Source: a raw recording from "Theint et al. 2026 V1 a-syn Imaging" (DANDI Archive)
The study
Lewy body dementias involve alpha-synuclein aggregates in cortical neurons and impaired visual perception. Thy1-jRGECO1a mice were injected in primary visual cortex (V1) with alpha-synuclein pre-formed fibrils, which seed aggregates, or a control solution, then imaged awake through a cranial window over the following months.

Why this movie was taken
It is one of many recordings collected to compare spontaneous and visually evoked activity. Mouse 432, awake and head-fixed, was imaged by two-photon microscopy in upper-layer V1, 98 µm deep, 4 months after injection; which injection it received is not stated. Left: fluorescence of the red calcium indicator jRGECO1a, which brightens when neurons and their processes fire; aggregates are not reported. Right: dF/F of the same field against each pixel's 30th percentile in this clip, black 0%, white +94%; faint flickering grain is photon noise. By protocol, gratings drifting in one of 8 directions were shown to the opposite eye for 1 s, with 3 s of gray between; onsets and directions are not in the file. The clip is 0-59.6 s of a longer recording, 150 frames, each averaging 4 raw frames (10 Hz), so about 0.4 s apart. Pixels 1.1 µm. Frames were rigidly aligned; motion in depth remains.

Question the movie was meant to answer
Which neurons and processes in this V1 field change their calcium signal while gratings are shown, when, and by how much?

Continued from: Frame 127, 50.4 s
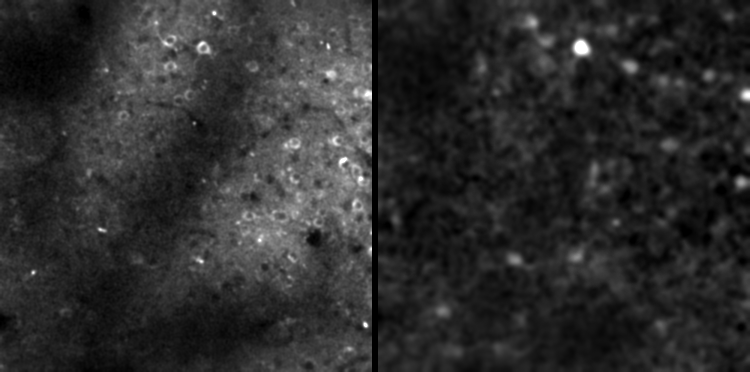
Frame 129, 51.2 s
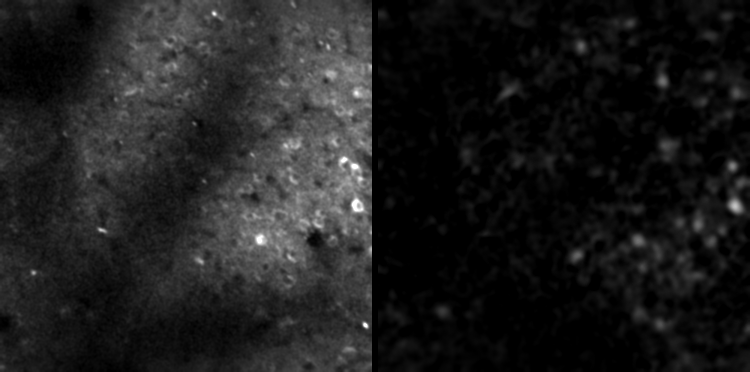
The broad recruitment at 50.4 s collapses within 0.8 s, while a few right-side neurons fire late. The saturated upper cell is still strong at 50.8 s but only faint at 51.2 s, and the upper right-edge cell also loses its strong signal. Two other right-side cells, including a paired ring-shaped one, peak at 50.8 s and then fade. Their delay suggests continued or later spiking rather than one synchronous volley.

A lower right-edge ring then takes over: it is already visible at 50.4 s, begins to rise at 50.8 s and is the strongest signal at 51.2 s, so calcium entry is likely.

Neuropil drops to or below baseline across the left and upper tissue, with a weak patch left in the lower right, consistent with ebbing shared input. However, the upper cell's bright ring and upper-left rings also fade from raw fluorescence as a compact lower-right body swells, so a depth shift probably exaggerates the collapse. Late responses to a grating remain possible but unproven.

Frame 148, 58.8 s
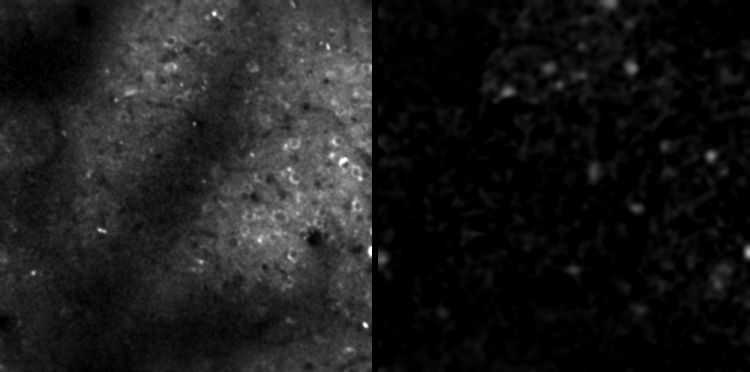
The network returns to sparse firing, then several upper and central cells fire in the strongest joint burst since 2.4 s. By 52.4 s the lower right-edge ring has lost its signal but remains visible and dimmer, supporting calcium clearance. At 53.2 s a right-hand ring beside a compact bright body and a lower right-edge cell reach 70-80%. Only the ring stands out in the near silence at 53.6 s; it stays visible as it dims, so it probably spiked. An upper-left cell at 55.6 s and a low cell at 56.0 s fire singly before another lull at 56.4-56.8 s.

The upper cell that saturated at 50.4 s is back at the top of the scale at 57.2 s and holds through 57.6 s, with a cell near the upper right edge. At 58.0 s four more cells switch on within one 0.4 s step: two upper cells and a low one reach the top of the scale and a right-hand one about 83%, over neuropil raised by about 6%. Two upper cells are still strong at 58.4 s, and nearly all have faded by 58.8 s.

The 57.2 s start precedes the suggested 4 s rhythm by over a second, but the 58.0 s peak lies within about 0.4 s of it. Spontaneous firing, a grating response, or both could be present.

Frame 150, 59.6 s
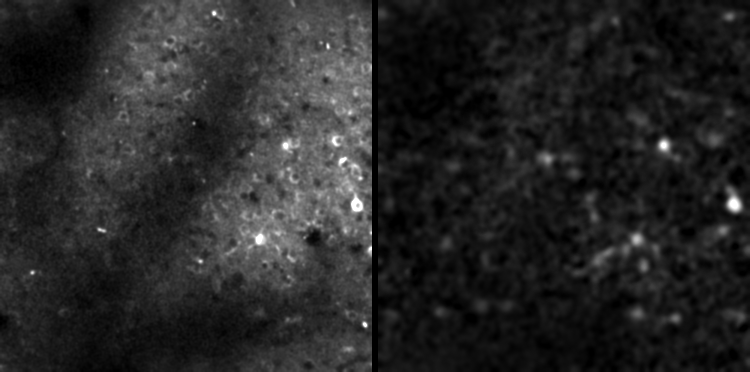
As the clip ends, the network hands over again: the scattered signals of 58.8 s fade and a stronger right-side group builds over 0.8 s. A right-edge ring cell and a compact body beside a ring, probably the right-hand pair noted earlier, rise together by 59.2 s and are at or near the top of the scale at 59.6 s. Both were already visible and now brighten plainly in raw fluorescence, so calcium entry, probably from successive spikes, is likely. The right-edge cell's process lights up too, as expected if calcium enters its dendrite.

Lower down, a process brightens at 59.2 s, when the compact soma near its end has only begun to rise. At 59.6 s that soma reaches about 70% and several thin processes radiate from it, so this is probably one neuron whose dendrites fill with calcium as it spikes. Dendritic input could precede somatic spiking, but compact puncta dim at 59.2 s, so a slight depth shift may have refocused the process.

Neuropil reaches about 7%, a moderate recruitment. It begins about 1.2 s after the 58.0 s burst and 0.8 s after the nearest time on the suggested 4 s rhythm, so it could be a delayed response or spontaneous firing.

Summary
Upper-layer V1 neurons spike, calcium enters, and jRGECO1a brightens, then dims as calcium is cleared. Throughout this movie activity is sparse. Small, changing groups of neurons fire in relays lasting about one to two seconds, separated by lulls (for example 12.8-13.2, 20.8-22.0, 28.8, 49.2 and 56.4-56.8 s). Many bursts end within 0.4-1.2 s, while some cells stay raised longer. In anaesthetised Thy1-jRGECO1a mice the signal halves in under 0.2 s after a visual response (PMC6181368), so these long signals probably mean repeated spikes.

Wider recruitments occur near 2.4, 8.4, 14.8-15.6, 18.4, 22.8, 24.4, 26.8, 30.0-30.4, 34.4, 50.4 and 58.0 s; 2.4 and 58.0 s have the most strongly active tissue, and neuropil rises most at 2.4 and 50.4 s, by about 10-11%. Most lie near multiples of 4 s from the first; 8.4 and 24.4 s do not, nor does firing at 33.2 or 45.2 s, so spontaneous activity probably mixes with any visual response. The last group builds at 59.2-59.6 s.

In the deepest lulls the tissue dims by about 10% while compact unresponsive puncta do not, so neuropil swings mostly reflect activity rather than light or focus. Those puncta do dim at 51.2 s, and less at 9.2 and 59.2 s, where movement makes gains and losses less reliable.

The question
The movie answers this partly. It shows which structures change and roughly when: many right-side ring-shaped somata, upper, central and left-hand cells, some processes, and weak, broad neuropil. The strongest cells reach or exceed the +94% display limit, so their true peaks are unknown. The best-supported changes are in rings visible before and after brightening, at 17.2-20.4, 23.2-24.0, 33.2-34.4 and 45.2-46.8 s, and in the right-edge ring at 59.6 s.

It does not show which changes gratings caused. Mean fluorescence has a weak 4 s component here, at the edge of what chance would give, and cell bursts have none that stands out. The same mouse's deeper field and another mouse's grating recording show a clear 4 s cycle in mean fluorescence, and a black-screen recording shows none, so a visual contribution is plausible. Stimulus times are missing, and direction tuning or treatment effects cannot be judged.

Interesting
1. In the right-hand pair, the compact body signals at 10.0-10.4, 24.4-25.6, 35.6 and 59.2-59.6 s, but its ring-shaped neighbour leads at 26.8 s and again at 50.8 s. These may be two adjacent neurons with different inputs. I am moderately sure they are separate, less sure their inputs differ. Volumetric imaging with separate traces, aligned to grating direction, would test this.

2. Several compact bright bodies, such as those at the upper edge and in the left-hand tissue, persist from 0.0 to 59.6 s with little dF/F. Indicator accumulated in lysosomes is the likeliest reading: jRGECO1a forms bright, poorly responsive lysosomal puncta in mouse V1 (PMC4846379), including in Thy1 lines (PMC6181368). Lipofuscin or unhealthy processes remain possible. Their weak responsiveness is clear; their identity is a guess. Spectral imaging and later histology, including lysosomal and alpha-synuclein markers, could separate these.

3. A process low in the tissue brightens at 59.2 s, before the compact soma near its end peaks at 59.6 s with several processes radiating from it. Dendritic input may precede spiking, but confidence is low because the plane probably moved slightly. Faster imaging with sparse labelling and a calcium-insensitive reference fluorophore would help.

